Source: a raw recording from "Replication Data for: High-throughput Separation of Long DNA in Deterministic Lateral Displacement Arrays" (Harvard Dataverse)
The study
The authors drive purified, dye-stained DNA of different lengths by pressure through PDMS pillar arrays (deterministic lateral displacement) and record where it travels across the array at different speeds and concentrations. There are no cells or enzymes; motion is passive transport.

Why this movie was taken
The collection compares inlet and outlet views across pressures, samples and devices. In the re-run test, material collected at the highest pressure was run again to check whether fast flow breaks long DNA. This is thought to be the first pass (inferred from file order): phage T4 DNA (166 kbp), 12 µg/mL, in 1x TE with Pluronic, 22 °C, listed pressure 3000 mbar, about 29 mm/s in the gaps. Grey is widefield fluorescence of YOYO-stained DNA; pillars are unstained (pitch about 18 µm, gaps 2.8 µm, row shift 1/50). The view is the array inlet, where sample enters along one side next to DNA-free buffer; flow is inferred to run bottom to top. 10x, 1.6 µm/pixel; 299 consecutive frames, 51.7 ms apart (50 ms exposure), 15.42 s. The time flow started is unknown. Moving DNA is motion-blurred, apparent pattern motion may be aliased, and single molecules cannot be followed. Contrast is fixed, gamma 0.7, with light smoothing.

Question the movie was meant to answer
How is the DNA distributed across the array inlet at this pressure, as a reference for the outlet and the re-run, and does that distribution change during the recording?

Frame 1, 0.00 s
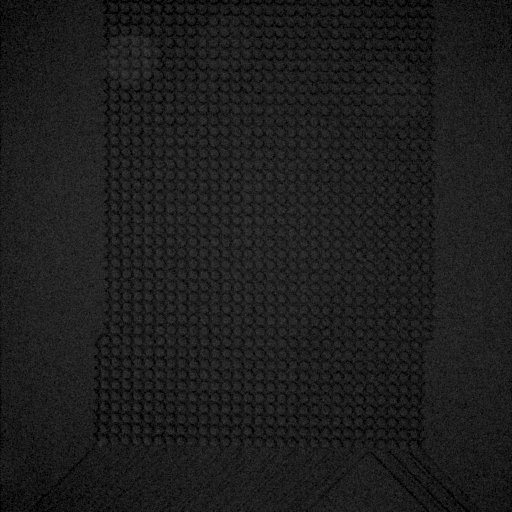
The system is purified phage T4 DNA, 166 kbp coils stained with YOYO, carried through a PDMS pillar array by pressure-driven flow. At rest such a coil is known to be micrometre-sized, comparable to the 2.8 µm gaps. In deterministic lateral displacement, small objects follow the streamlines zigzagging between pillars, while objects above a critical size are bumped along the tilted rows. For these gaps and this row shift, a widely used empirical formula [PMC7770818] puts that size near 0.6 µm for rigid spheres. DNA is soft, so at high speed shear can stretch it and change its effective size, and crowded coils can interact. This run probes where T4 DNA travels at about 29 mm/s, as a reference for asking whether fast flow breaks it.

At this moment no DNA stream is detectable. Several channels converge on the array's entrance, and a set of three narrow parallel ones at one corner probably carries the sample, yet neither they nor the pillars downstream show a band above background. The pillars, outlined by darker rims, look brighter than the gaps, so most of this faint signal probably comes from PDMS or out-of-focus light rather than DNA in the fluid. One patch several pillars wide, near the opposite wall, is brighter, perhaps from retained dye or earlier illumination. Sample may not have arrived, or it may be too dilute to detect; one frame cannot show whether fluid is moving.

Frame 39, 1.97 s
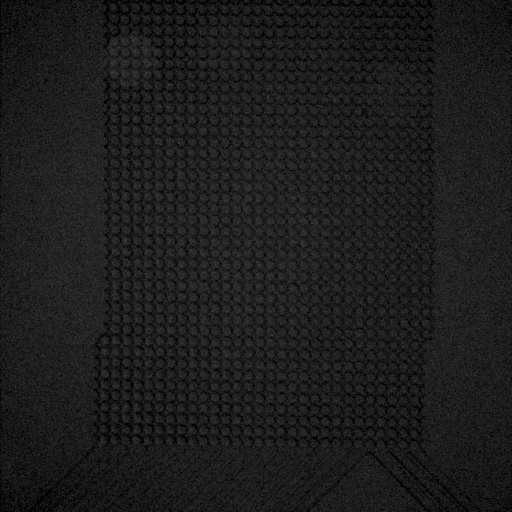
Nothing measurable changed in the DNA over these two seconds: neither the presumed sample channels nor the pillars downstream of them develop a band above background. At the listed speed, fluid would cross this roughly 0.8 mm view within a small fraction of a second, so if flow is running the array has been refilled many times. Any interruption in delivery must therefore have lasted at least these two seconds. Either T4 DNA is not yet reaching the array, or the stream is too dilute, weakly stained or weakly lit to rise above the noise. It is also possible that nothing is flowing.

The bright patch near the far wall keeps its place and rounded outline, and two fainter, broader patches, not mentioned earlier, are also stationary in the downstream part of the view. Free DNA or dye in moving fluid would be swept away, so these probably come from material bound to or absorbed in the PDMS, or from something out of focus. They do not mark the sample stream, and their steadiness cannot show whether fluid is moving.

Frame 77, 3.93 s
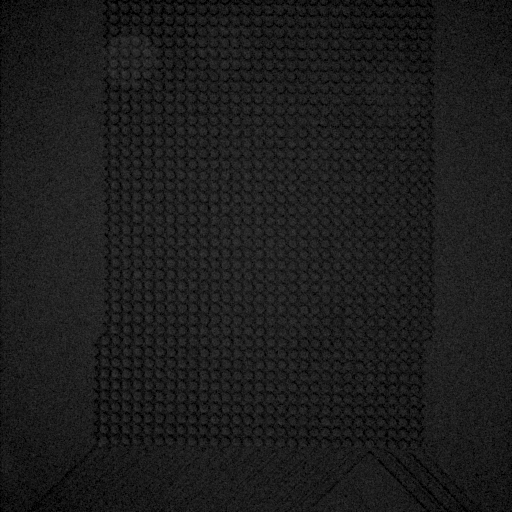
T4 DNA still forms no detectable stream, and its distribution has not measurably changed: the presumed sample channels and the pillars just downstream stay at background, with only noise between frames. The entrance pillars also gain no lasting bright deposits, so there is no sign of stained DNA snagging or clogging there. Pluronic is known to limit such sticking, but without visible DNA this is no test of it.

High speed alone would not hide the DNA. In a continuous stream, the shorter residence of each coil is offset by more coils passing, so blur spreads the signal without dimming its average. At the listed 12 µg/mL, T4 DNA would amount to roughly one molecule per 15 µm³, dense enough that a well-stained, well-lit stream should probably show. Sample not reaching the array, or weak staining or illumination, is therefore more likely. The fixed patches remain in place and reveal nothing about transport.

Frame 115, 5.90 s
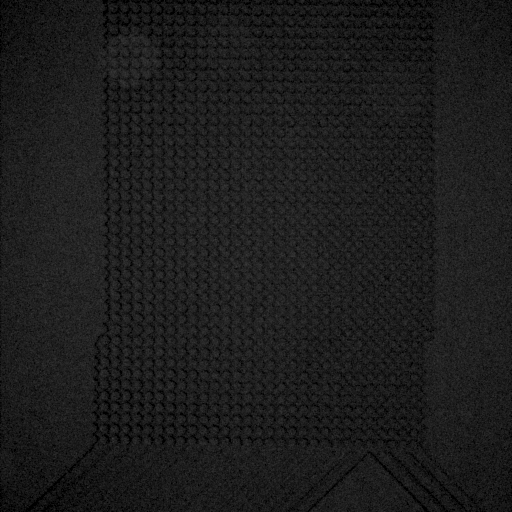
T4 DNA still forms no detectable stream. The presumed sample channel and the pillars fed by it stay at background, so the DNA distribution at this inlet remains unmeasured rather than shown to be steady. No stained material collects at the entrance either.

The device itself looks different by the end of the interval. Across much of the array the pillars' dark rims go from nearly closed rings to partial arcs, while the walls of the converging inlet channels sharpen, mostly in the last few tenths of a second. This is probably a focus change, by hand or by drift. PDMS is soft and is known to bulge under pressures of bars, so a change in applied pressure could also have shifted the focal plane, but nothing here separates the two. No fluorescence arrives along the sample side with this change, so it is not evidence that DNA has entered or that flow has started.

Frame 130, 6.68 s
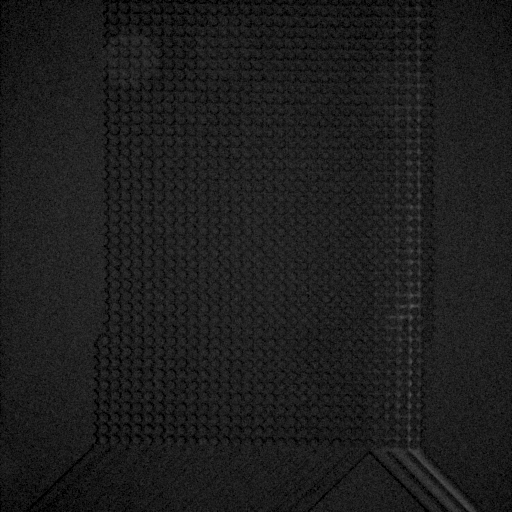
T4 DNA has now reached the array. Its YOYO signal first emerges near 6.3 s in the sample feed, strongest in the channel nearest the sample-side wall, and at the array entrance. It forms a clear stream by 6.52 s and a much brighter one by 6.68 s, running along the sample-side wall through the whole view. The far end follows within about 0.1 s, as expected if transit is far shorter than the steady rise in the incoming concentration. That rise probably reflects a front smeared out in the feed channels, or a pressure ramp.

The coils occupy only about four or five columns, and the buffer side stays dark. Bumping at a 1/50 row shift would move them by only about one pitch here, so this view cannot separate it from zigzag.

Around the wall step, where the array gains a lane on the sample side, DNA forms bright crosswise bars. They span a few rows at and just upstream of the step, staggered from row to row, so coils are probably diverted sideways, slowed or trapped there.

The earlier darkness is best explained by sample that had not yet arrived.

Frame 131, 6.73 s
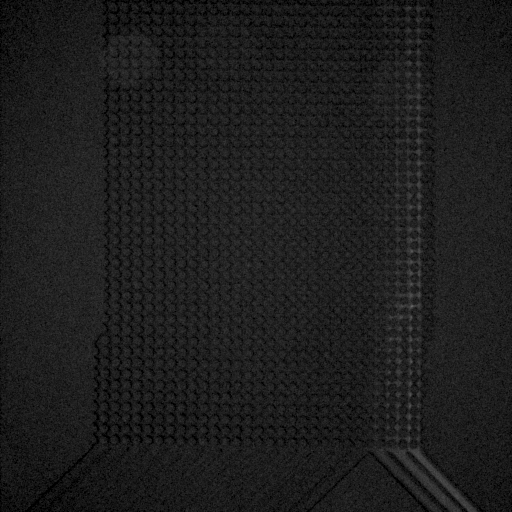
T4 DNA supply keeps rising, and its stream becomes more even along the array rather than spreading across it. The downstream half brightens by roughly a third within a single frame, while the crosswise bars at the wall step hold their strength and so stand out less. The coils now fill more of the sideways spaces between rows as well as the flow gaps, so their signal partly rings the pillars. They still keep to the same few sample-side columns, and the buffer side stays dark.

The listed speed and array geometry imply a transit through this view of very roughly 50–100 ms, about one or two frames. Most coils in the stream have therefore probably been replaced, and the downstream rise fits a more concentrated front catching up. Bars that keep their rows while the coils around them are renewed suggest a fixed feature of the flow at the step, through which DNA is steadily diverted sideways, or some retention there; one frame cannot tell these apart. Concentrated long DNA is known to form density waves in other pillar arrays [PMC10893274], but bars that stay in place do not by themselves point to such a wave.

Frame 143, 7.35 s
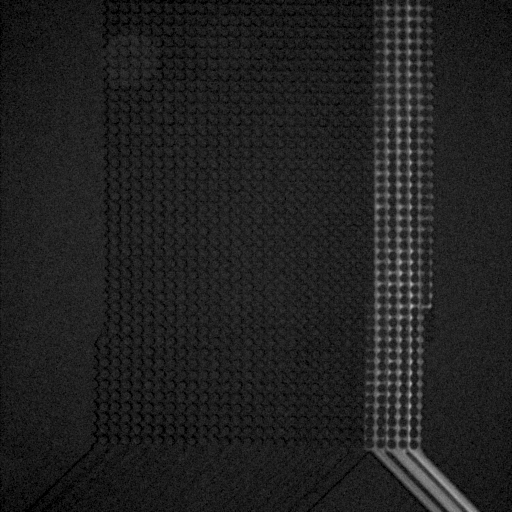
T4 DNA supply keeps climbing at a nearly constant pace, with no sign yet of a plateau; the signal in the feed channels roughly triples over this interval, and the array follows. A concentration front smeared out upstream is still passing. The stream spreads from four or five columns to about five or six. The outermost buffer-side lane is the newest: it is faint at the entrance and disappears before the far end.

The stream's buffer-side edge stays sharp. Coils this large are known to diffuse less than a micrometre during such a short transit, so the widening probably comes from dilute margins of the sample filling in, or a shift in sample-to-buffer flow.

From about 6.8 s, DNA also enters the wall lane that opens at the step, through a crosswise path and a bright corner. By 7.35 s this lane is still only about half as bright as its neighbour. Late filling suggests slow, sheltered flow there, possibly with some retention. Elsewhere the lanes and their junctions now dominate over the crosswise bars; faster waves could be averaged away within each exposure.

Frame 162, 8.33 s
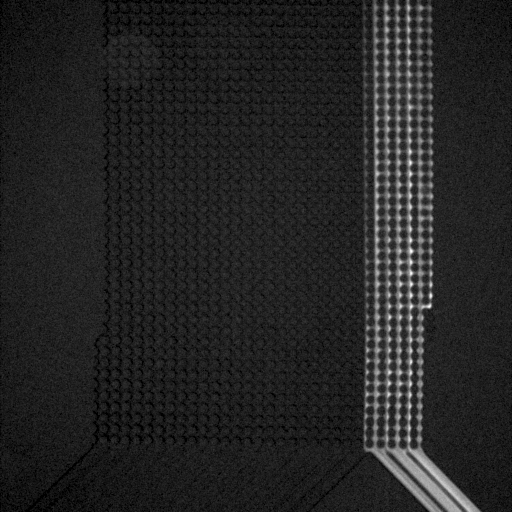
T4 DNA supply keeps rising, nearly doubling in the feed channels over this second. The rise slows after about 7.9 s but has not stopped, and the array follows. The feed channel nearest the buffer, dim at first, catches up, and the outermost lane it supplies fills next, from the entrance onward. This favours dilute margins filling in as the reason the stream widened; the boundary with buffer stays sharp.

That outer lane is now visible along the whole view but fades downstream, its far end reaching only about a third of its brightness near the entrance, up from less than a tenth. The wall lane beyond the step has also filled in. Loss along one edge lane and gain at the opposite side is what zigzagging coils crossing lanes a little at each row could produce: strict zigzag would drain a uniformly filled edge lane by roughly 70% over this distance. Because the lane is still filling, this is only a hint, not evidence against bumping.

The step corner and the start of the wall lane become brighter than most of the stream, especially from about 8.02 s. Slow flow is probably concentrating or retaining DNA there; sticking or entanglement cannot be distinguished.

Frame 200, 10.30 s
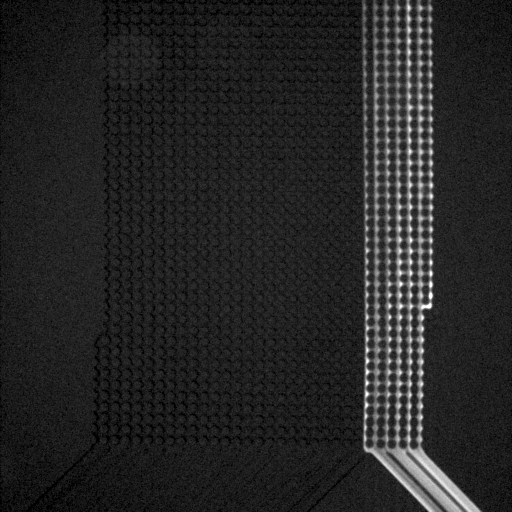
T4 DNA is now being redistributed before it even enters the array. In the central feed channel the signal rises only about 10%, but along the two outermost walls of the feed it nearly doubles, and by 10.30 s the stripe on the buffer-side wall clearly outshines the interior of its own channel. Slow fluid next to a wall is expected to fill last, but filling alone would only bring the margins level with the centre. Coils are therefore probably accumulating, or migrating sideways, along the outer walls of the feed.

The outermost buffer-side lane roughly doubles in step with the wall stripe that supplies it, and by about 9.3 s it is clearly continuous. Its far end settles at about half the brightness near the entrance from about 9 s, while the inner lanes keep about 85–95%. That is more than strict zigzag should leave in a uniformly filled lane and less than full bumping should. It hints at mixed behaviour, but coils concentrated at the lane's outer edge would also leave it late. The boundary with buffer stays sharp, and no coils appear in the lane beyond it.

Signal also builds along the wall lane from the step corner, as a chain of bright beads through many rows. DNA is probably being concentrated by slow flow or retained near the wall, though individual coils staying there cannot be resolved.

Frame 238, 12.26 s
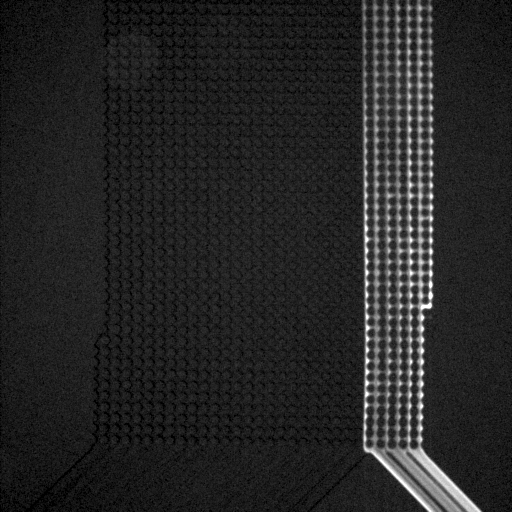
T4 DNA in the feed holds a steady total signal, but its distribution keeps shifting outward. The central feed channel has passed its maximum and loses about 15%, while the stripes along the two outermost walls gain about 30%. Only the walls bounding the whole group of sample channels brighten this strongly, so the redistribution probably begins upstream, in a shared channel. Near-wall fluid moves slowly, so a steady total signal need not mean a steady throughput of DNA.

The array lanes inherit this pattern. The lane that follows the sample-side wall up to the step gains along its whole length and from about 11 s is the brightest lane over most of the view, while a central lane dims. The outermost buffer-side lane brightens until about 11.8 s, then levels off; by 12.26 s it rivals its neighbour even at the far end. Its far end still carries about half the near-entrance signal, so the extra brightness reflects what the feed delivers and does not strengthen the case for bumping.

Short crosswise links light up at different rows, usually for a single exposure, as passing clumps or local density fluctuations would. The width of the stream and its sharp boundary with buffer do not change, and the step corner stays bright without visibly blocking the array.

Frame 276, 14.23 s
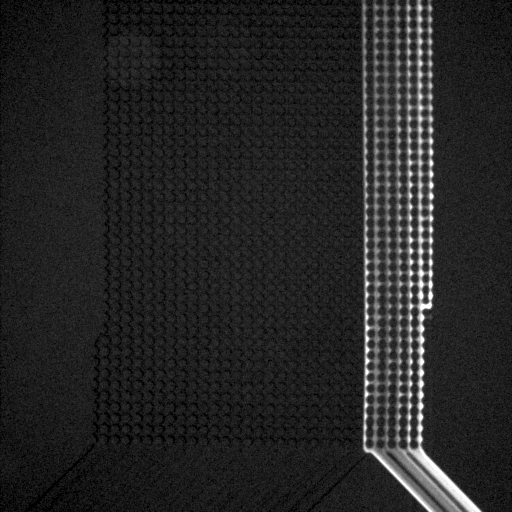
T4 DNA is shared ever less evenly among the lanes, following its feed. The central feed channel and the inner part of the one nearest the buffer keep dimming, while the sample-side channel grows brighter. In the array, the lane beside the wall lane gains another 20–30%, and a central lane loses about as much along its whole length. Because the loss is already present at the entrance, uneven delivery is the main cause; neither bumping nor zigzag is isolated by this pattern.

The outermost buffer-side lane stays level, and so does the fraction of its signal that survives to the far end. A steady supply with a steady partial loss fits coils that leave this lane only in part, though mixed bumping, edge-concentrated DNA and slow accumulation remain alternatives.

At 13.56 s a bright crosswise link appears just inside this lane, several times brighter than its surroundings, and is gone in the next frame, probably a passing clump or very brief snag. Between the wall lane and its neighbour, one link behaves differently: from about 13.6 s it flares again and again at the same row, so local flow or a snag point there may repeatedly gather DNA.

The buffer boundary stays sharp, and the step corner remains bright without visible obstruction.

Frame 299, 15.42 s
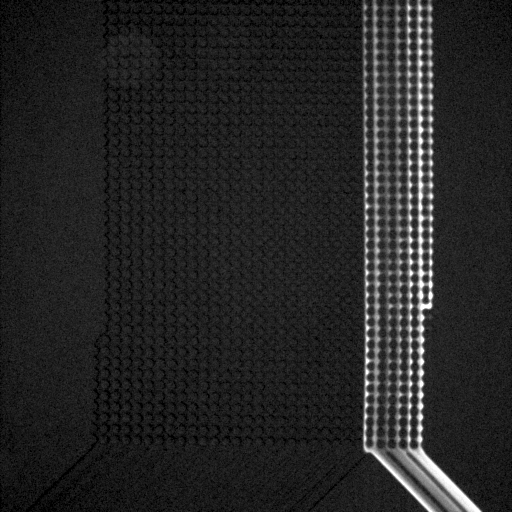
T4 DNA keeps entering, and its footprint does not visibly change: the same lanes carry coils, and the boundary with buffer stays sharp. The uneven sharing persists and still begins in the feed, where the sample-side channel and the stripe on the buffer-side wall stay bright while the interior between them dims slightly further. The lane beside the wall lane therefore remains the brightest, and the central lanes stay dim along their whole length. Brightness at the strongest spots has reached the recording's limit, so the true contrast is larger than it looks.

Crosswise links continue between sample-side lanes. One at 14.44 s lasts a single exposure, as a passing clump would. Another, at 15.01 s, lights up between the wall lane and its neighbour at the row that has flared repeatedly since about 13.6 s, which points to a site where DNA is gathered and released rather than to chance clumps alone. The step corner stays bright without visible blockage.

For this inlet, the total signal settled after the sample arrived, but the distribution across lanes kept shifting, so later frames give a stable footprint and not a stable profile. Stream position here cannot reveal whether coils have broken; that needs the outlet and re-run.

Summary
Pressure drives YOYO-stained T4 DNA coils through pillar gaps close to their own size. Whether a coil zigzags with the flow or is bumped along the tilted rows depends on its effective size, which stretching and crowding can alter. No DNA was detectable until about 6.3 s. A focus shift at about 5.6–5.9 s preceded its arrival, so a pressure change may have caused both, though this is unproven.

By 6.52 s the coils formed a clear stream along the sample-side wall, with crosswise bars around the wall step. Supply rose steadily to about 7.9 s, then more slowly, and its total signal levelled off by about 11 s. The wall lane filled from about 6.8 s, and the outermost buffer-side lane was continuous by about 9.3 s and stopped brightening near 11.8 s. Meanwhile DNA shifted outward within the feed itself: stripes along its two outermost walls strengthened from about 8.3 s, while the central feed channel lost about 30% of its signal between 10.3 and 15 s. The array lanes followed, bright at the edges and dim in the centre. The boundary with buffer stayed sharp, and the array did not visibly block.

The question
The movie answers this partly. At the inlet, DNA occupies a narrow, sharp-edged band of six lanes, seven beyond the wall step, beside the sample-side wall, with no detectable DNA on the buffer side (10.30–15.42 s). The distribution does change: from absent (0–6.2 s), through arrival and widening (6.3–9.3 s), to a stable footprint whose lane profile keeps drifting toward the edges. Frames after about 10.30 s therefore suit a reference for stream position, but a lane profile should be quoted with its time. The outermost lane keeps about half its signal over some 33 rows, more than strict zigzag of a uniformly filled lane would leave and less than full bumping would. The uneven feed prevents a firm classification, and the row shift amounts to only about one pitch in this view. Breakage cannot be judged here; the outlet and re-run must show it.

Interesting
First, DNA becomes concentrated at the outer walls of the feed while the centre dims (8.3–15.42 s). I am confident of the change and not of its cause. Slow near-wall fluid may still carry more concentrated sample while the fast centre becomes dilute, coils may be retained at the walls, or they may migrate. Linear polymers in channel flow are reported to leave the centre but also to be pushed off the walls, and in simulated mixtures with stiffer star polymers chains were displaced toward the walls [PMC6403976], so migration is not a simple fit. Imaging farther upstream, and repeating with small dye and dilute DNA, would separate these.

Second, the step corner stays bright from about 8 s and the wall lane becomes beaded. Slow flow probably concentrates or retains DNA there, with moderate confidence. Switching to DNA-free buffer would test this: retained coils would remain, and flowing ones would clear. If long coils are held or damaged there, gel sizing of the recovered DNA could show it.

Third, crosswise links behave in two ways. Most flashes last a single exposure (for example 13.56 and 14.44 s), while bars around the step hold their rows from 6.4 s and one link beside the wall lane flares repeatedly at the same row from about 13.6 s. Flashes may be clumps or brief snags; recurrent sites suggest local flow. In other pillar arrays, DNA at much higher concentration (400 µg/mL) gathers in vortices upstream of pillars and is shed periodically [PMC10893274]; whether that happens at 12 µg/mL of this longer DNA is a guess. Microsecond strobed exposures across concentrations and pressures would distinguish them.

